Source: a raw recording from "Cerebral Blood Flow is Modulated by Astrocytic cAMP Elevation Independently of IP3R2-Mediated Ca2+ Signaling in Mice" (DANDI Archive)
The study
The authors ask whether a rise in astrocyte cAMP changes the diameter of brain vessels, and whether this needs calcium release through IP3R2. bPAC, a bacterial enzyme that makes cAMP under blue light, is expressed in mouse cortical astrocytes by AAV. Controls and IP3R2 knockouts are compared.

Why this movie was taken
It is one of many recordings, from the comparison group for the bPAC mice. Male, 11 weeks, ketamine-xylazine anaesthesia; the raw file's strain field names an Itpr2 line, but the caption says control. Somatosensory cortex is seen from above with a one-photon macroscope. Albumin-mScarlet labels plasma, so surface vessels are bright. Left: fluorescence. Right: smoothed change from the first 18 s, -5% (black) to +5% (white). Bright lines along both walls mean widening, dark lines narrowing, one of each movement. Blue light: 18.9 to 21.9 s; dimming of all vessels during it is camera leak. The 150 frames are about 0.8 s apart (0 to 119.2 s), each averaging four raw frames; this is an excerpt. Small sideways shifts were corrected and broad brightness changes divided out; even brightening of vessels may be background bleaching. Scale not recorded; view may be rotated or mirrored.

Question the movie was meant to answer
In a control mouse, does vessel diameter change after a 3 s blue-light pulse, and if so where and when?

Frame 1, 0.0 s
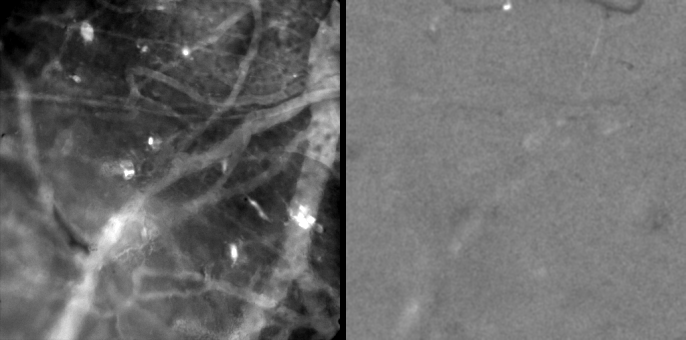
The pial vessels on the surface of somatosensory cortex are at rest, about 19 s before the blue light. Albumin-mScarlet fills their plasma and reveals a thick branching trunk, a broad vessel along one side and many finer branches crossing the dark parenchyma. Which are arteries and which are veins cannot be settled from one frame. Arteries are the likelier movers, because rings of smooth muscle set their diameter, whereas veins have little muscle and mostly follow passively.

Astrocytes, unlabelled here, wrap penetrating vessels and capillaries with endfeet and form the glial limit beneath the pia. In other work they release vasoactive signals, and cAMP and IP3R2-dependent calcium are candidate triggers. Where bPAC is expressed, blue light would raise astrocyte cAMP. This animal is from the comparison group, so the pulse tests what light, heat and spontaneous vasomotion do by themselves under ketamine-xylazine.

Diameters now sit close to their 18 s average, as the change map is almost uniformly grey. Faint bright patches within the main trunk lack paired wall lines, so they probably reflect slight differences in plasma signal or focus rather than dilation. The thin dark edges on a few small vessels are also unpaired, and residual tissue movement could explain them.

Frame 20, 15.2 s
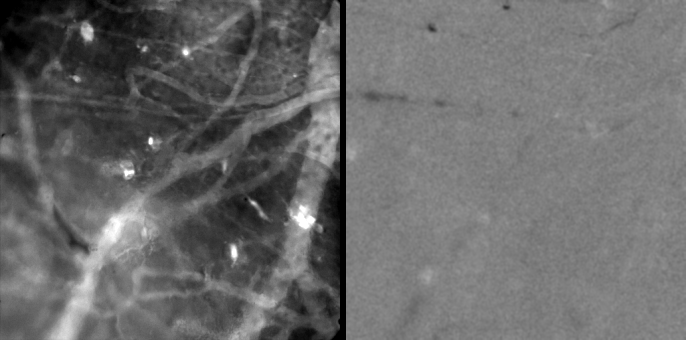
The pial vessels remain near their resting calibre, still before the blue light. Neither the main trunk nor the broad side vessel develops matching lines along both walls, so no sustained dilation or constriction is visible. The bright patches in the trunk have faded and given way to faint dark streaks, which supports reading them as fluctuations in plasma signal or focus.

One fine vessel crossing the cortex does swing: slightly brighter than baseline around 8 to 10 s, it now carries a broken dark streak. In so thin a vessel the two wall lines could merge, so slight narrowing is possible, as is a passing increase in red cells displacing labelled plasma. However, small bright spots away from this vessel also go from bright to dark, suggesting that a slight focus shift or tissue movement contributes. Spontaneous vasomotion cannot be excluded, but this variation precedes the pulse and sets the background against which any later response must stand out.

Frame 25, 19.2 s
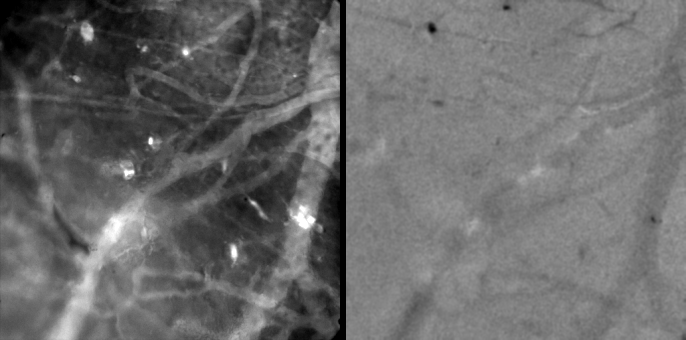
The pulse has only just begun, and the pial vessels show no dilation or constriction that can be credited to it. The broad side vessel, the trunk and finer branches darken together across their full width at 19.2 s, which fits the camera leak, since narrowing would darken the walls and spare the lumen. Relaxing or contracting smooth muscle would also be unlikely to act on every vessel within a fraction of a second.

Small local changes began before the light. Bright patches in the trunk and along a distant vessel emerge between about 15 and 17 s, and a thin bright line along one margin of the upper trunk appears by 18.4 s. A thin branch far from the trunk has carried an intermittent dark line since about 13.6 s. None forms a matching pair of wall lines, so slight movement, focus drift or plasma fluctuation is likelier than a calibre change, though weak vasomotion remains possible. The fine vessel's dark streak had largely faded by 17.6 s, so any narrowing there was transient and unrelated to the pulse.

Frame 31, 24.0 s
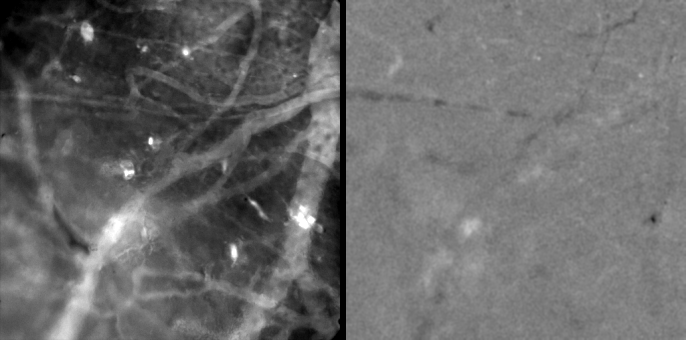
The pial vessels return to near-resting appearance as the blue light ends, so the dimming was not constriction. The broad side vessel and trunk stay darkened across their width through 21.6 s and largely recover by 22.4 s, faster than smooth muscle would be expected to reverse a real narrowing in so many vessels at once. Neither then shows paired wall lines, and their widths stay within about 1% of rest, so the larger vessels give no clear diameter response in the first two seconds after light.

The fine vessels are the exception, and they change in opposite directions. The crossing vessel's dark streak reappears during the pulse, is clear by 20.8 s, and reaches farther toward the trunk by 24.0 s, continuing faintly into a small branch. Meanwhile a small forked branch beside it brightens and is clearest from 22.4 s. Outlasting the leak, the streak could be slight narrowing or more red cells displacing plasma. A similar streak, and a weaker brightening of the fork, accompanied each other around 15 s, so slow spontaneous vasomotion or plasma redistribution is a plausible guess; timing alone cannot credit the light. The trunk's bright patches predate the pulse and remain unpaired.

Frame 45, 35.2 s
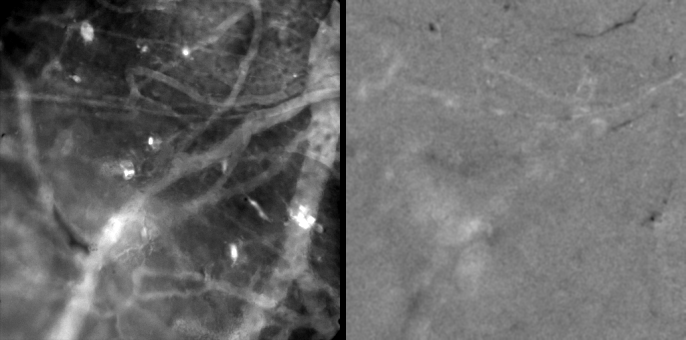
The larger pial vessels still show no sustained diameter response up to about 13 s after the light ends. At 25.6 s many vessels carry one dark and one bright margin, the mark of the tissue shifting sideways. Most of this is gone by 28.0 s, but the upper trunk keeps a dark lower margin that deepens to 35.2 s while its upper margin is faintly bright at times, so this vessel probably stays slightly displaced rather than constricted.

Neighbouring fine vessels behave differently. The crossing vessel's dark streak shortens, nearly fades by 29.6 s, partly returns, then gives way to faint brightening at 35.2 s. A fainter vessel beside it, running from the fork toward the looped branch, brightens at 25.6 to 27.2 s and stays mildly bright. Opposite changes in such close neighbours fit redistributed plasma and red cells, or separate vasomotion, better than a shared light response.

The branch descending to the upper trunk shows short bright lines on both margins of its lower end at 34.4 to 35.2 s, where it is about 3 to 4% wider than at rest, so brief local dilation is possible. The distant thin branch's dark line, present before the light, deepens but weakens abruptly at 31.2 s, when a dark structure at the field edge jumps, so displacement is likely. The patch straddling the trunk strengthens and spreads.

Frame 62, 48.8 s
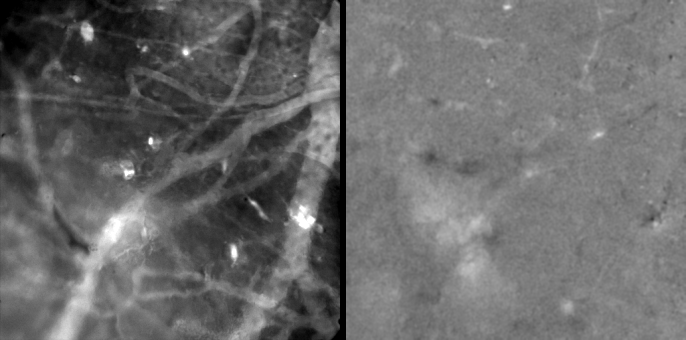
The faint vessel linking the fork to the looped branch brightens together with both from 36.8 s, about 15 s after the light ended, then all but the fork return to baseline. The brightening peaks at 37.6 s, at roughly 1.5% along the link, weakens by 40.0 s, partly recovers at 41.6 s and is lost by 43.2 s. In vessels this thin, brightening across the width could be brief dilation with merged wall lines. Its spread along one connected path and its abrupt end make fewer red cells and more labelled plasma along a shared flow path at least as plausible. The crossing vessel, lying just beside the link, brightens only mildly and in short segments that outlast the event, and gains a dark spot from 46.4 s. An earlier, weaker brightening of the link makes a recurrent spontaneous change likelier than a single response to light.

The descending branch's paired lines fade by 38.4 s, leaving a bright spot on one margin at 40.0 to 44.0 s. The distant thin branch stays dark to 48.0 s and weakens abruptly at 48.8 s. The trunk's lower margin stays dark without a partner, and neither trunk nor broad side vessel changes calibre clearly. The patch grows to about 1% above baseline on both sides of the trunk and crosses vessel borders. Fine detail nearby stays equally sharp, so a focus change is not an easy explanation; uneven background or pooled plasma remains possible.

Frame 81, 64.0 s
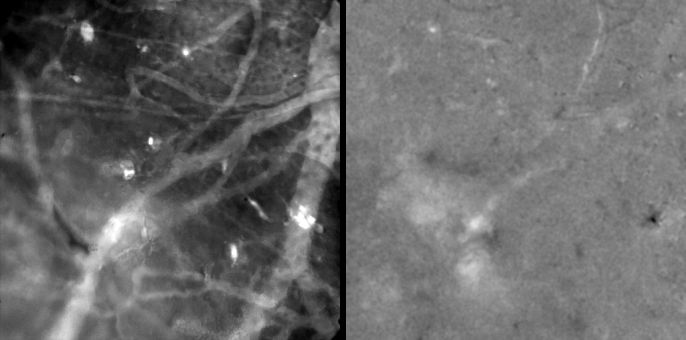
The branch descending to the upper trunk shows the most persistent calibre-like change, though it is still short of clear dilation. A bright line along it, patchy at 48.8 s, becomes more continuous by 59.2 s and remains at 64.0 s. It follows one margin only: that margin has moved slightly outward while the other has stayed, leaving the lower stretch about 2 to 5% wider than at rest. A sideways shift should darken the opposite wall, and no clear dark line appears, so slight one-sided widening is possible; uneven plasma brightness could also produce it. Smooth muscle relaxing slowly under anaesthesia is a guess. The same stretch swings by several per cent in another recording of this field, even before its light, so the pulse cannot be credited.

The trunk gains a similar faint line along its lower margin, continuous with the diffuse patch and unpaired, so drift remains likelier. The patch itself keeps strengthening on both sides of the trunk. The fine crossing vessel darkens from about 50 to 53 s, with short dark segments lasting to 56.0 s, and is near baseline by 64.0 s, as expected from passing red cells or vasomotion. Brief lines elsewhere at 56.0 s probably reflect tissue movement. The broad side vessel shows no paired wall change.

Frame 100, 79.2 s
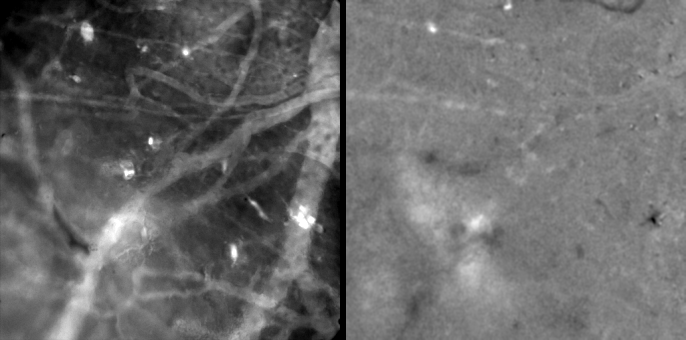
The fine crossing vessel brightens again, more than 40 s after the light. Short segments appear by 66.4 s, extend along most of its length by 74.4 to 76.8 s, and weaken slightly by 79.2 s, with the looped branch faintly joining in around 74 to 77 s while the fork is at or below baseline. Slight dilation with merged wall lines is possible. A fainter parallel line runs beneath it, but several fine vessels lie side by side there, so it is not a secure wall pair. Because this vessel has swung both ways since before the pulse, slow vasomotion or changing plasma and red-cell content remains likelier than a delayed light response.

The branch descending to the upper trunk flickers: its marginal line shrinks to a spot at 66.4 s, returns most strongly at 69.6 s, persists until 72.0 s, then fades. At 69.6 s many neighbouring vessels gain bright and dark margins too, so tissue movement adds to whatever calibre change is present. The trunk's lower margin line also disappears. Farther down, a dark streak, bordered by a bright one at 66.4 s, suggests tissue shift or focus drift rather than constriction. The broad side vessel shows no clear calibre change.

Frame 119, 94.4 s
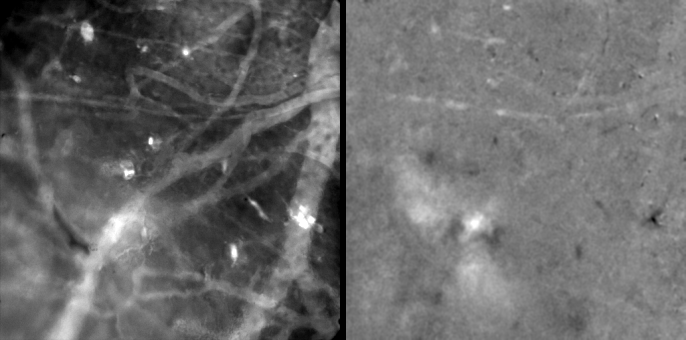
The fine crossing vessel stays brighter than baseline, more than 70 s after the light, while the larger pial vessels hold their calibre. Its signal shrinks to a short stretch by 81.6 s, lengthens again by 86.4 s, forms a nearly continuous thin line towards the upper trunk at 92.0 s and is uneven by 94.4 s. With wall lines merged, slight dilation is possible, but this patchy waxing and waning also fits changing plasma and red-cell content along the vessel. Similar swings before the pulse still make slow vasomotion or flow variation likelier than a delayed light response.

The branch descending to the upper trunk brightens at one short spot from 84.0 to 86.4 s and loses it by 89.6 s; the vessel is locally about 5% wider there, but too briefly for sustained dilation. The upper trunk carries only a faint, unpaired line, and the broad side vessel shows slight even brightening at most. The patch by the trunk strengthens only slightly, while the dark arc beside it breaks up after 81.6 s. Its slow, one-way growth is unlike the swings of the fine vessels, so uneven background or slowly pooling plasma is likelier than a vasomotor change.

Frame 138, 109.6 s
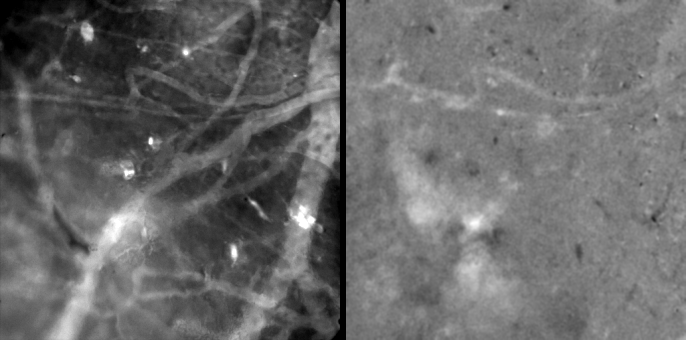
The looped branch brightens along its length together with a small forked branch and the fine vessel linking them, about 88 s after the light. The fork strengthens from 104.8 s; the loop appears faintly then, dims at 107.2 s and is clearest at 109.6 s, when the path is nearly continuous. Slight dilation with merged wall lines is possible, but a change confined to connected branches, resembling that at 37.6 s, also fits a shift towards more plasma and fewer red cells along a shared flow path. Slow vasomotion could drive such a shift, though that is a guess, and the delay gives no reason to credit the pulse.

The fine crossing vessel keeps only broken bright segments, which lengthen at 104.8 s and then shorten. A brief line beside the trunk at 99.2 to 102.4 s fades, while a diffuse spot appearing by 104.8 s farther up has no wall pattern. The trunk and broad side vessel show no clear calibre change.

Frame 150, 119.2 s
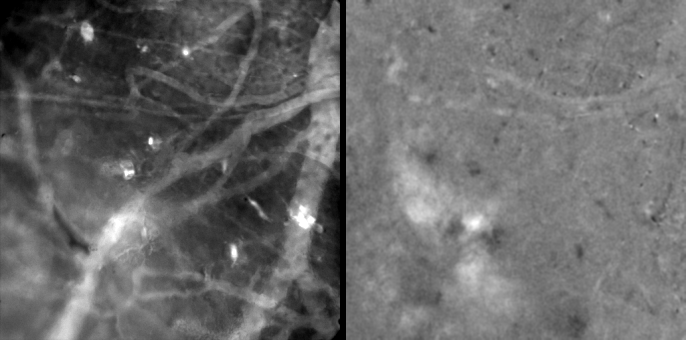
The fine vessels keep fluctuating to the end of the recording, and the two lying side by side do so partly independently. The path linking the fork to the looped branch loses its continuous brightening by 111.2 s, returns partly at 114.4 s and is largely gone at 116.0 s. The neighbouring crossing vessel instead holds a thin, nearly unbroken line from about 112.8 to 116.0 s, whether or not the link is bright. That line breaks up by 117.6 s, leaving the fork clearly and the loop faintly bright at 119.2 s. Focus drift should affect such close neighbours similarly, so this independence favours vessel-specific changes. Reversal within about 1.6 s suits shifting plasma and red-cell content better than slow muscle relaxation, although brief calibre changes remain possible.

The trunk and broad side vessel still lack paired wall lines and end within about 2% of their resting width. The diffuse patch, now more than 1.5% above baseline on both sides of the trunk, is the largest lasting change and has no wall pattern. Over nearly 100 s after the pulse, this control therefore shows no clear light-locked diameter change in its larger vessels, only small-vessel variation like that seen before the light; changes too small for this map cannot be excluded.

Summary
Smooth muscle sets the calibre of pial arteries, while veins mostly follow passively. Astrocyte endfeet wrap penetrating vessels and capillaries, and cAMP made by bPAC in these cells is the proposed signal. This comparison animal shows what light and spontaneous activity do without that test condition. Before the light, the larger vessels held their calibre, while a fine crossing vessel swung from slightly bright (8 to 10 s) to dark (15.2 s). The larger vessels dimmed across their width from 19.2 to 21.6 s and recovered by 22.4 s, as camera leak would. The crossing vessel's dark streak returned by 20.8 s, outlasted the light and nearly faded by 29.6 s; it was dark again at 50 to 53 s and mostly bright after 66 s. A separate faint vessel linking a fork to the looped branch brightened at 25.6 to 27.2 s, strongly at 36.8 to 39 s, and at 109.6 s. These swings probably reflect vasomotion or changing plasma and red-cell content. The descending branch widened by a few per cent in its lower part from about 32 s. The trunk and broad side vessel stayed within about 2% of resting width and never developed clear paired wall lines.

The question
This control shows no clear diameter change attributable to the pulse in its larger vessels, so the movie answers the question partly. The 24.0, 48.8, 94.4 and 119.2 s frames support this. The map can reveal such a change: in another field of this mouse, after the same 3 s pulse, a large vessel shows paired bright walls and widens by about 1%. In other work blue light alone dilated surface arterioles, but not veins, in mice lacking light-sensitive proteins (PMC5290324). Arteries are not identified here, so a quiet trunk and side vessel could partly mean that they are veins. The descending branch shows bright lines on both margins at 34.4 to 37.6 s, but its later widening is one-sided, and it varies as much in another recording of this field before the light. In the fine vessels wall lines would merge, so calibre and plasma content cannot be separated. One recording under anaesthesia cannot speak for the group, nor can it test bPAC or IP3R2.

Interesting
First, fine vessels fluctuate along connected paths (37.6, 109.6 s), yet close neighbours change separately: at 24.0 s the crossing vessel is dark while the fork is bright. Local flow may be redistributing plasma and red cells, or single vessels may show independent vasomotion. I am fairly sure the changes are vessel-specific but unsure of the cause. Fast two-photon line scans of diameter and red-cell flux would separate these.

Second, a diffuse bright area straddling the trunk, just emerging before the pulse, strengthens steadily to more than 1.5% by 119.2 s. The image stays equally sharp, and in another recording of the same field this stretch of trunk is about a tenth dimmer, so something there changes over longer times. Albumin pooling in tissue or perivascular space is possible, but confidence is low, because uneven background could contribute and the patch crosses vessel borders. Depth stacks with a second plasma tracer of different size could decide.

Third, the broad side vessel contains small dark spots that stay in place throughout and look the same in that other recording. Similar spots lie over neighbouring parenchyma, so cells or tissue above the vessel are likelier than adherent leukocytes excluding plasma. Confidence is moderate; leukocyte labelling with depth-resolved imaging would distinguish these.

